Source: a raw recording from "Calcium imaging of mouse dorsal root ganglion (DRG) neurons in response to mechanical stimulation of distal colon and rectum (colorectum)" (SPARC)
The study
The authors keep mouse dorsal root ganglia (DRGs) connected to the colorectum ex vivo, stimulate the gut mechanically and then chemically, and record which DRG neurons respond and where they lie.

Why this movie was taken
It is one of many recordings, made ganglion by ganglion, and was not chosen for what it shows. It is the L1 DRG of a male mouse, 20.8 weeks, zymosan group (treatment not described further). VGLUT2 sensory neurons express GCaMP6f, brighter when calcium rises; widefield. Only a small share of a ganglion's neurons serve the colon. The stimulus, read from the file name, is probably graded colorectal distension (15 to 60 mmHg); onset times are not recorded. Top: fluorescence as deposited, reduced in size. Bottom: same field, aligned, each spot's rise over its baseline relative to its surroundings (black none, white 4%), lightly smoothed; it hides field-wide changes, and movement, focus shifts or debris can light it up. Rings or crescents there during tissue shifts are probably dust. 175 frames, 0 to 34.8 s; one frame in 12 kept, so brief events can be missed. Scale unknown.

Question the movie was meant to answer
Do any neurons in this ganglion change calcium during the recording, and if so, which and when?

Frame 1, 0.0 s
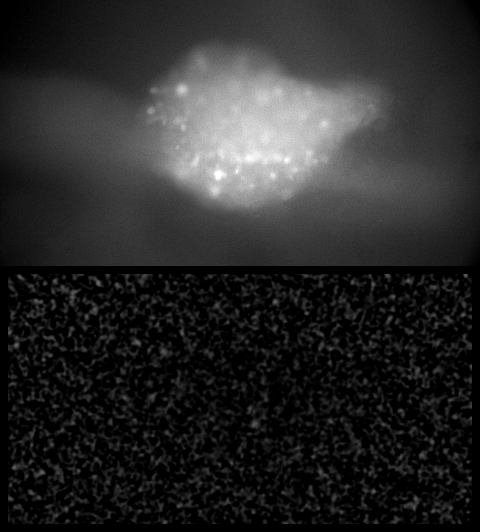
The L1 dorsal root ganglion holds the cell bodies of sensory neurons, each with one axon branch running to the periphery and another into the spinal cord. The dim bands leaving either side of the ganglion are probably its nerve and root. In colorectal afferents, stretch of the gut wall is known to open mechanosensitive channels in the endings and trigger action potentials. When these spikes invade the soma, calcium enters through voltage-gated channels and GCaMP6f brightens, within tens to hundreds of milliseconds, then fades over about a second. The presumed graded distension therefore asks which few somata receive colonic input, and at what pressure. L1 lies within the lumbar splanchnic supply, so only sparse responders are expected.

At this moment the ganglion appears quiet. Many VGLUT2 somata stand out above a diffuse glow from out-of-focus cells, especially along the lower margin and in a small cluster at one end, but steady brightness may reflect reporter level, focus, resting calcium or poor health, so it does not mark activity. The change map shows only fine noise, equally strong outside the tissue; one faint spot over the lower ganglion barely exceeds it and cannot yet be called a response.

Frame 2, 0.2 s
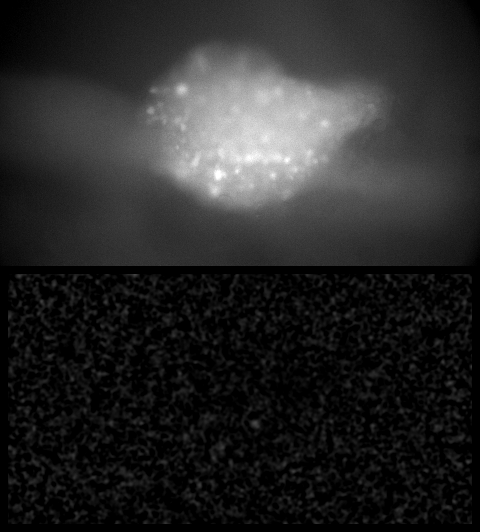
The ganglion stays quiet over these 0.2 s, with no VGLUT2 soma showing a new calcium rise. The one change since the first note is in how to read the faint spot over the lower ganglion. It remains in the same place at about the same strength while the surrounding speckle reshuffles, so random noise is now a less likely explanation. It lies along the row of bright somata there, so it could be one neuron holding slightly raised calcium, perhaps from ongoing firing or the tail of a transient that began before recording.

A spike-driven transient starting now should have climbed visibly over this interval, and this spot did not. Its rise is only about one percent, so a slight focus offset or bleaching relative to its baseline could produce the same steady signal. A later fall or a clear increase would help separate these. Nothing yet indicates that colonic stretch is reaching this ganglion.

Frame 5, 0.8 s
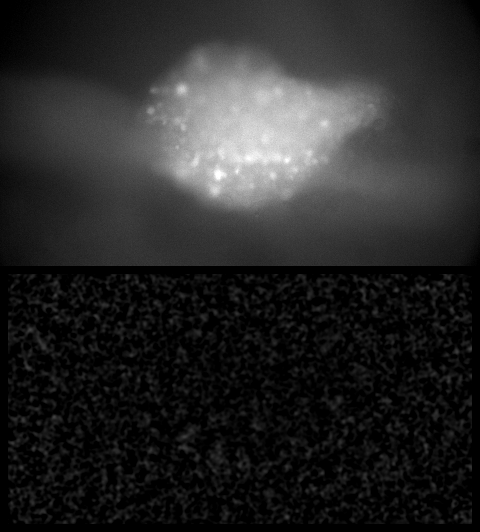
The faint spot in the row of bright somata has faded into the noise, weakening over about half a second, while the ganglion still shows no clear new calcium response. That fall fits the end of a small GCaMP6f transient that began before recording, as calcium is pumped out of the soma and leaves the indicator. It argues against a neuron firing steadily. At only about one percent, though, a slight focus drift could also produce it, so I would not count this cell as a colonic responder.

Faint, diffuse patches now come and go among the bright somata at the lower margin, near the nerve side. One is elongated rather than soma-shaped, and a similar streak appears outside the ganglion, over the dim band, where there are no obvious cell bodies. Calcium in neurons cannot explain that streak. The ganglion does not shift sideways in this interval, so a slight change of focus is the likelier cause. Either the presumed distension has not begun, or any L1 response is too weak to detect.

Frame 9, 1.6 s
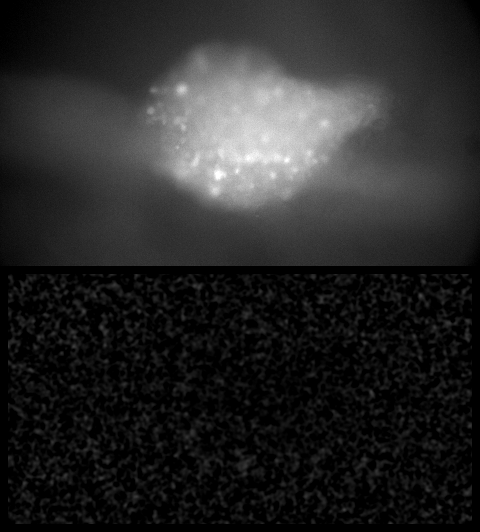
The ganglion stays nearly quiet, but two weak calcium rises may pass through its lower part in this interval. A broad patch over the lower margin strengthens from about 1.0 to 1.6 s, reaching roughly half a percent. A soma-sized spot in the row of bright somata, beside the one seen at the start, rises by about one percent near 1.2 s and is already weakening by 1.6 s. That brief rise and fall would suit one or a few spikes loading a soma with calcium that is soon cleared.

Both are close to the noise and seen only once, so I would count neither as a response. The diffuse patches near the nerve side and the streak over the dim band fade by about 1.2 s. Their loss together still favours a slight focus change there, since separate neurons would have no reason to match a streak without cell bodies. If these two rises are neuronal, they probably reflect ongoing firing, as nothing yet suggests that the presumed distension has begun.

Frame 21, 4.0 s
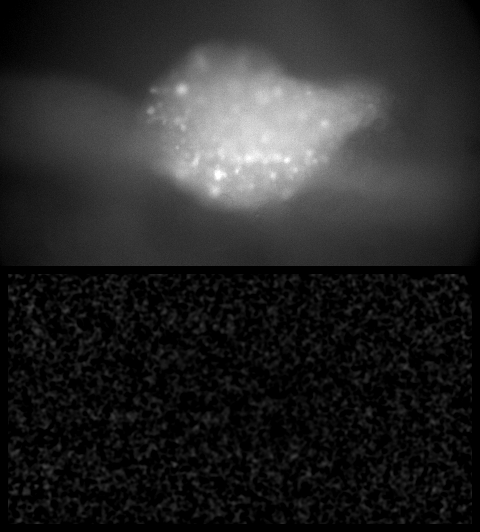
The ganglion stays quiet through these 2.4 s, and no VGLUT2 soma in focus shows a calcium rise that lasts from one moment to the next. The broad faint patch over the lower margin has sunk back into the speckle, which supports the earlier decision not to count it as a response. The bright somata keep the same relative brightness, so their glow still says nothing about firing.

A sustained discharge, such as a stretch-sensitive colonic afferent would probably give during a held distension, should let calcium build up in the soma over several frames, and none does. Zymosan in the colon is known from other work to sensitize afferents, which can include spontaneous firing, but no ongoing bursts stand out here. Isolated spikes could still be missed, since a single spike adds little calcium and out-of-focus glow dilutes the signal.

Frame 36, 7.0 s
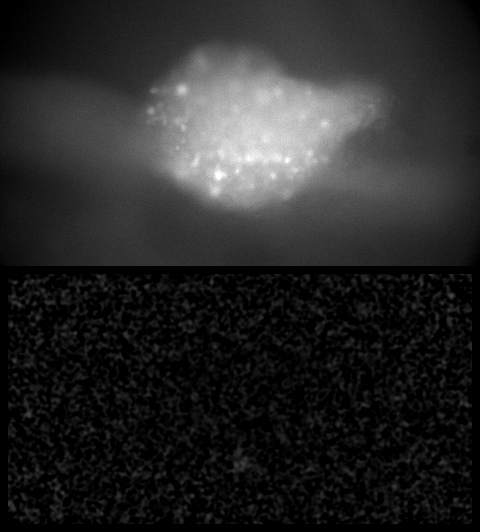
The first pressure step has probably reached the gut, and a faint calcium rise follows it near the ganglion's lower edge. At about 4.8 s the whole ganglion shifts by roughly 3% of a soma's width and stays there, as it might if the filling colorectum pulls on the attached nerve. The pressure itself is not recorded. No VGLUT2 soma responds at once.

The rise lies below the row of bright somata. It is absent through 6.0 s, not discernible at 6.4 s, and just above the speckle at 6.8 to 7.0 s, so it developed within about half a second, about 2 s after the shift. That is fast enough for spikes invading a soma and opening its voltage-gated calcium channels. The ganglion is no longer moving by then, which mildly favours a neuron over a movement effect.

The patch is wider than the sharp somata and does not coincide with a conspicuous one, so it could be a deeper neuron, its GCaMP6f signal blurred by tissue above. It sits where the weak patch rose near 1.6 s, before the shift, so this cell may also fire without distension. At about one percent or less, it is only a candidate.

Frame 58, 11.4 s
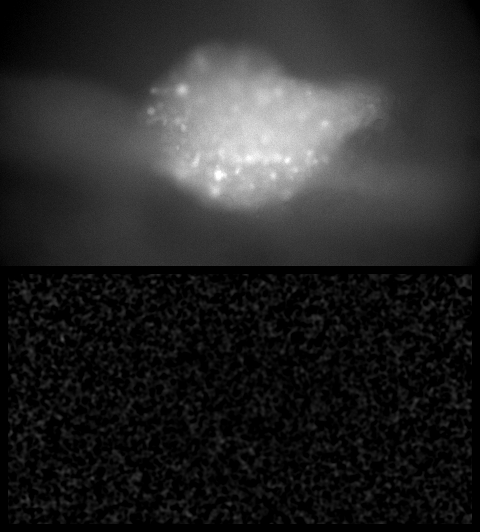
One neuron near the ganglion's lower edge probably fires in two short bursts and then stops, making this the best candidate so far. The patch climbs until 7.4 s, falls to about half by 7.8 to 8.0 s, rises again to about one percent at 8.6 to 9.2 s, then declines for over a second and is close to the speckle by 10.4 s. Two peaks need repeated spikes, each group loading the soma with calcium that is partly cleared in between.

The ganglion holds its displaced position until about 9.7 s, moves back, and shifts again at about 11.3 s. A hold of about 5 s matches the 5-s distension steps used in this kind of preparation (PMC6513768), so the first step probably ran from 4.8 to 9.7 s and a second has just begun. The patch changes while the ganglion is still, so sideways movement does not explain it; a local focus shift remains possible.

Firing that starts 2 s into the step and fades as it ends could be distension-evoked. It could also be spontaneous, given the weak earlier rise at the same place. No other VGLUT2 neuron shows a lasting rise.

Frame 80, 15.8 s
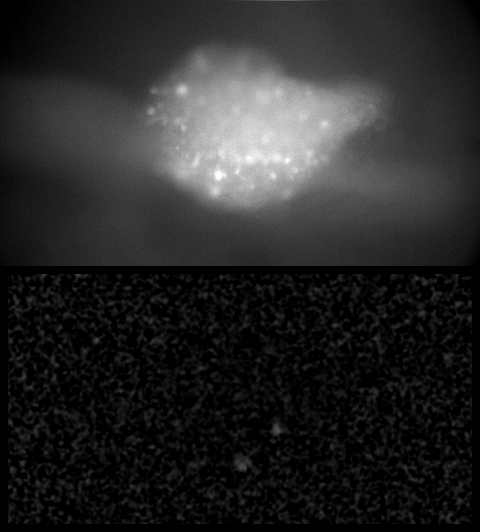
Two neurons in the lower ganglion now probably fire, each on its own schedule, while the ganglion holds the displaced position that probably marks a second pressure step. The candidate near the lower edge becomes active again: its patch emerges at 12.4 to 12.8 s, just over a second after the shift, peaks at 13.4 to 13.6 s at a little over one percent, falls to well under half by 14.4 s, then returns at 15.0 s and persists at 15.8 s. Repeated rises and falls fit short spike bursts, each loading the soma with calcium that is cleared in the pauses.

A second, smaller spot within the row of bright somata appears at about 14.0 s and climbs through 15.8 s, as expected if continued spikes add calcium faster than it is removed. It grows while the first is falling, and other bright somata stay flat, which argues against a shared focus shift and strengthens the neuronal reading of both. Its place matches the weak rise near 1.2 s.

Rises remain about one to one and a half percent. Distension could be recruiting both cells, but the row neuron starts nearly 3 s after the shift and the lower-edge bursts are irregular, so spontaneous firing fits as well.

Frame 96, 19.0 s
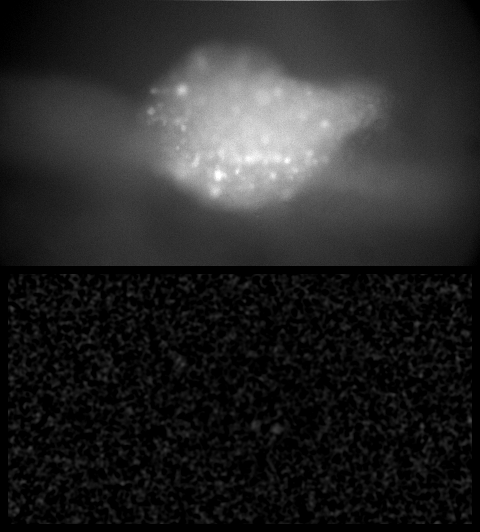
The two candidate neurons now part ways: the one near the lower edge falls silent, while the one in the row of bright somata stays active. The lower-edge patch dips at 16.2 to 16.4 s, is strong again at 16.8 s, nearly lost at 17.4 s, faintly back at 17.6 to 18.0 s and gone from 18.2 s, as expected once spiking stops and the soma clears its calcium. The row neuron's rise persists throughout, weakest at 17.4 s and strong again by 17.8 s. Lasting about five seconds, it has outlived any single GCaMP6f transient, so repeated spiking is probably refilling the soma.

The ganglion moves back at about 16.2 s and shifts again, further, at about 17.7 s, so pressure was probably released and a higher step begun. The row neuron weakens towards the end of that gap and recovers with the new shift, which would suit a stretch-sensitive afferent. But it never falls silent in the gap, and the shift itself could disturb the signal briefly, so ongoing spontaneous discharge remains possible.

At 19.0 s a second, fainter spot appears beside it in the row. It may be a neighbour starting to fire, as the ganglion is not shifting then, but seen once it is only a candidate.

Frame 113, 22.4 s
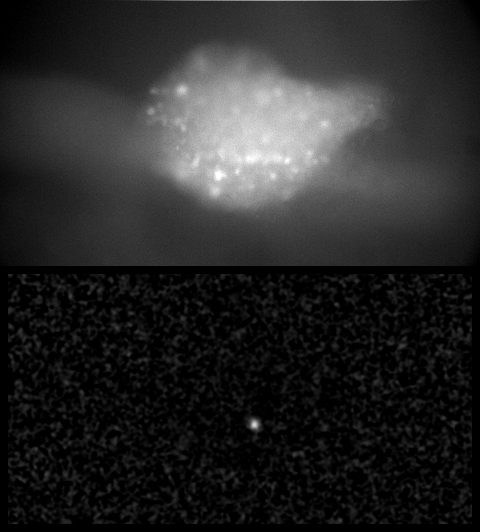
A neuron in the row of bright somata now fires in what are probably two strong bursts, giving the clearest calcium response so far. It is the faint neighbour seen at 19.0 s, and it sits where the fading spot lay at the start of the recording, so it is probably the same cell, already active before any shift of the ganglion. Its compact, soma-sized rise climbs to nearly four percent at 20.2 to 20.8 s, falls to about a third by 21.8 s, then rebounds by 22.4 s to over three percent. Closely spaced spikes would load the soma with calcium faster than it is cleared; the decline over about a second fits clearance once firing slows, and the steep return a second burst.

The earlier row neuron keeps firing alongside it. It dips at 19.4 s, recovers from 19.8 s, peaks at 21.0 s about as high as before, and is lost by 22.4 s while its neighbour surges. Their separate courses make shared movement or a focus shift unlikely. Both are active while the ganglion holds its third displaced position, so distension could be driving them. The stronger cell starts over a second into that hold and bursts twice under apparently constant load, so spontaneous bursting remains possible. The lower-edge neuron is silent.

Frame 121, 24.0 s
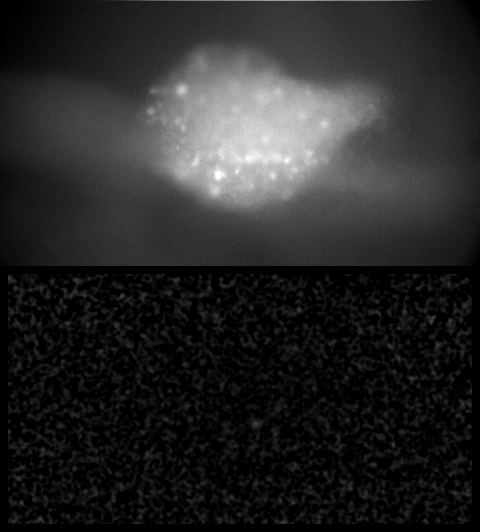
The row neuron has probably stopped firing after its second burst, and its soma is now clearing the calcium that the spikes let in. Its GCaMP6f rise is still strong at 22.6 s, drops to about half by 23.0 s, then shrinks more slowly until only a faint trace remains at 24.0 s. A fast fall with a slower tail, and no rebound, fits calcium being pumped out of the cytosol and into internal stores while the indicator releases it, with little new entry. A few late spikes could be stretching the tail.

The ganglion moves back at about 22.7 s, after a hold of about 5 s, so the third pressure step has probably ended. Firing that stops with the release would suit a stretch response. However, the signal was already falling at 22.6 s, and the earlier burst ended while the load was still held, so the match may be chance.

The spot stays compact as it fades, which further supports a single soma over a tissue shift. Returning almost to baseline means this cell did not keep discharging at its burst rate, so it looks phasic rather than tonic. The earlier row neuron and the lower-edge neuron stay silent, and no new cell joins.

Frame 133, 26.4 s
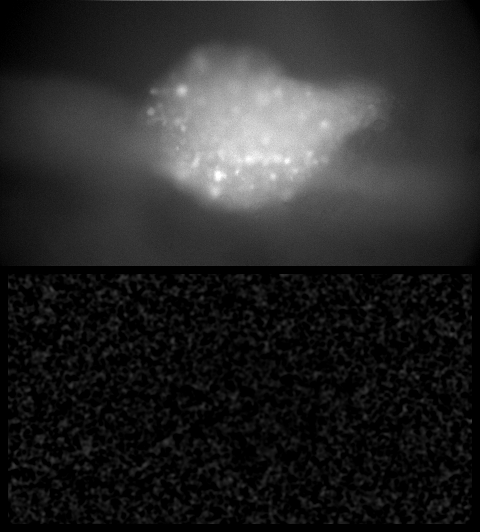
The ganglion falls silent again, although a fourth and largest pressure step has probably begun. At about 24.3 s the ganglion shifts by roughly 6% of a soma's width, the biggest shift so far, and stays displaced. No neuron answers it clearly within the next two seconds.

The row neuron finishes clearing the calcium from its second burst. Its compact trace is slightly stronger at 24.4 s than at 24.0 s, weakens by 24.8 s, lingers at the edge of the noise and is gone by about 26.2 s. The small hold could reflect a few late spikes, perhaps evoked as the pressure rose, but it coincides with the shift, so movement may contribute. There is no third burst, which supports a phasic discharge that has ended.

The earlier row neuron shows at most a brief flicker near 24.2 s, the lower-edge neuron shows no rise, and no other VGLUT2 soma joins. If pressure is now at its highest, none of these three candidates is yet encoding it with firing strong enough to detect. That weakens distension as the simple cause of their earlier bursts, though some colonic afferents may respond late or fatigue.

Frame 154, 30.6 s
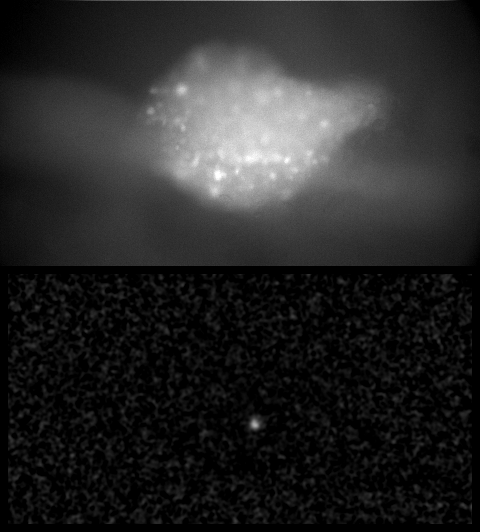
Two neighbouring neurons in the row of bright somata fire in overlapping bursts, then one fires again alone, ending the ganglion's silence. They occupy the same two places as before, so they are probably the earlier pair. The first row neuron leads, rising weakly from 26.6 s; the strong one joins at about 27.6 s. Both peak at 27.8 s at one to one and a half percent, weaken by 28.4 s and are lost by 29.2 s, as expected if each fired a short burst and then cleared its calcium. The start is over 2 s into the largest displacement of the ganglion, so a late response to high pressure is possible.

At about 29.2 s the ganglion moves back, so pressure was probably released. The strong row neuron then fires again alone: it returns at 29.6 s and climbs to nearly three percent by 30.6 s. Its burst outlasts the movement, and its neighbour stays dark. A stretch-encoding afferent should quieten on release, so this points to spontaneous bursting or perhaps a gut contraction after deflation.

Near the cluster at one end, a third small spot builds from about 28.2 s, peaks at 29.0 s and is gone by 29.6 s. It is narrower than a soma and ends as the ganglion moves, so it is only a candidate.

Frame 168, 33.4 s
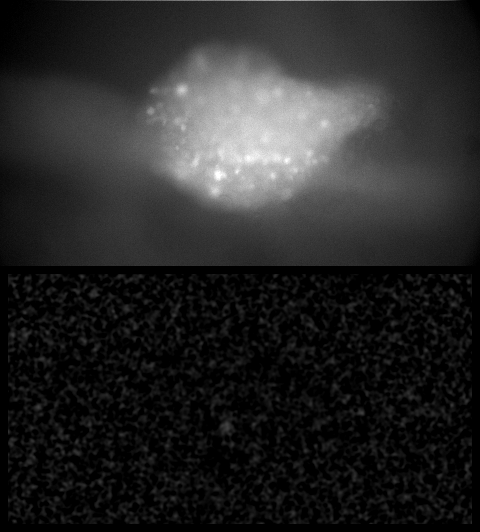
The row neuron's latest burst has ended and its soma clears the calcium, so the ganglion is nearly silent again. Its rise is still strong at 31.0 s, down to about half by 31.6 s, lingers at that level until 32.0 s and is close to the speckle by 32.4 s. This fall resembles the one after its burst near 22.4 s, as expected if most spikes stop abruptly and pumps and internal stores then remove the calcium, with perhaps a few late spikes holding the tail. The same rise and fall in one compact spot makes repeated phasic bursting the best reading, and the neighbour that fired with it earlier stays dark.

The ganglion stays in its returned position, so the gut is probably no longer distended.

At 33.4 s a fainter, broader patch appears in the lower ganglion, a short way along from this cell. It flickered briefly near 31.2 s, is hardly discernible at 33.0 s, and so arose within about 0.4 s, fast enough for spiking in another, probably deeper or out-of-focus neuron. At about one percent it remains only a candidate. If real, it fires without distension, so spontaneous discharge or a gut contraction would fit better.

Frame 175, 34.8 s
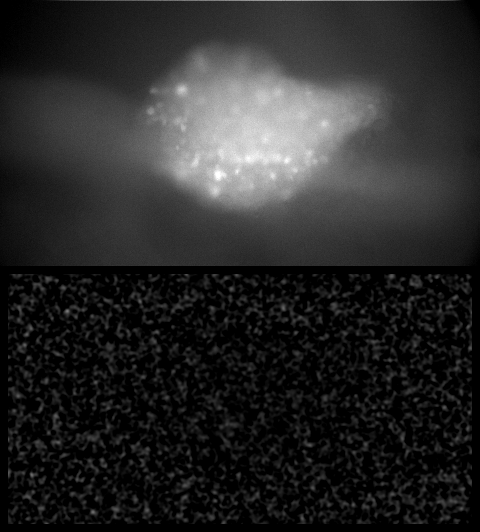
A neuron in the lower ganglion probably fires weakly until the end, supporting the 33.4 s candidate. Its broad, faint rise stays in place from 33.4 s, dips at 33.8 s, recovers by 34.2 to 34.4 s and is still slightly raised in the fluorescence at the end, although speckle across the whole field hides it in the last frame. Two humps suit two small groups of spikes. Its breadth suggests an out-of-focus soma, though a small focus shift could also give so diffuse a signal. The first row neuron may also rise briefly, by under one percent, at 34.0 to 34.4 s.

Over the whole recording, three VGLUT2 neurons changed calcium with good support: the strong row neuron, most clearly near 20 to 24 s and 30 to 31 s, its row neighbour, and the lower-edge cell. The ganglion shifted four times for about 5 s each, probably with four pressure steps, but none of the three follows all of them, and the strongest cell was active before the first and after the last. Such sparse activity is compatible with colonic input to L1, but looks at least partly spontaneous. Nothing here attributes it to zymosan.

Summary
VGLUT2 sensory neurons in the L1 ganglion send one axon branch to the periphery and another to the spinal cord. When spikes invade a soma, calcium enters through voltage-gated channels and GCaMP6f brightens; the signal then fades as calcium is pumped out or stored.

Three neurons carry most of the activity. The strong row neuron was already fading from a one-percent rise at the start, then peaked near 20.5 s (almost four percent), 22.4 s, 27.8 s and 30.6 s. Its row neighbour was active from about 14 to 22 s, with dips, and from 26.6 to 29 s. A lower-edge neuron fired in bursts from 6.8 to 10.4 s and 12.4 to 18 s, after a weaker rise near 1.6 s. A broad, faint rise at 33.4 s came last. Most somata showed no detectable change.

The whole ganglion also shifted slightly and held for about 5 s four times, near 4.8 to 9.7, 11.3 to 16.2, 17.7 to 22.7 and 24.3 to 29.2 s. These holds match the 5-s steps of 15, 30, 45 and 60 mmHg published for this kind of preparation (PMC6513768), and similar holds recur in other distension recordings of the dataset, whereas a shear recording of this ganglion shows a single long one. They probably mark the distension.

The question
Yes. The two row neurons and the lower-edge neuron change calcium. Each rises and falls repeatedly in one place, and the same three places are active in three other recordings of this ganglion. The small spot near the end cluster (28.2 to 29.4 s) and the patch at 33.4 s are only candidates.

Whether distension drove them remains unproven. If the shifts mark pressure, the row neighbour fits best, as it is active mainly in the last three steps, but the match is within chance. The strong neuron fires before the first step and after the last. All three also fire in the shear recordings, on other schedules. Afferents responding to both stretch and shear have not been found in the splanchnic supply (PMC6288476), so ongoing discharge is the likelier reading. The movie cannot show whether zymosan contributed.

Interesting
1. The strong row neuron fires in separate bursts rather than steadily, the last beginning 0.4 s after the presumed final release. Bursts could follow gut contractions or intrinsic membrane oscillations. I am confident of the repetition, unsure of the cause. Recording pressure alongside calcium, then cutting the nerve, would separate these.

2. The two row neighbours overlap at 19 to 22 s and again at 27.8 s, where one leads by about a second. They may share a stimulus or be coupled through satellite glia, whose coupling rises after colonic inflammation in mice (PMC4602093). Confidence is low, since each also fires alone. Longer recordings, gap-junction blockers and untreated controls would test it.

3. The lower-edge activity does not match a conspicuous soma and is about 1.6 times as wide as the row neurons' signals, so that cell is probably deeper; the brightest somata never visibly respond. Resting brightness may therefore be a poor guide to responsiveness, with some bright cells perhaps unhealthy or calcium-loaded. Confidence is moderate for the mismatch, low for the reason. Confocal imaging, retrograde colonic tracing and nerve stimulation would help.

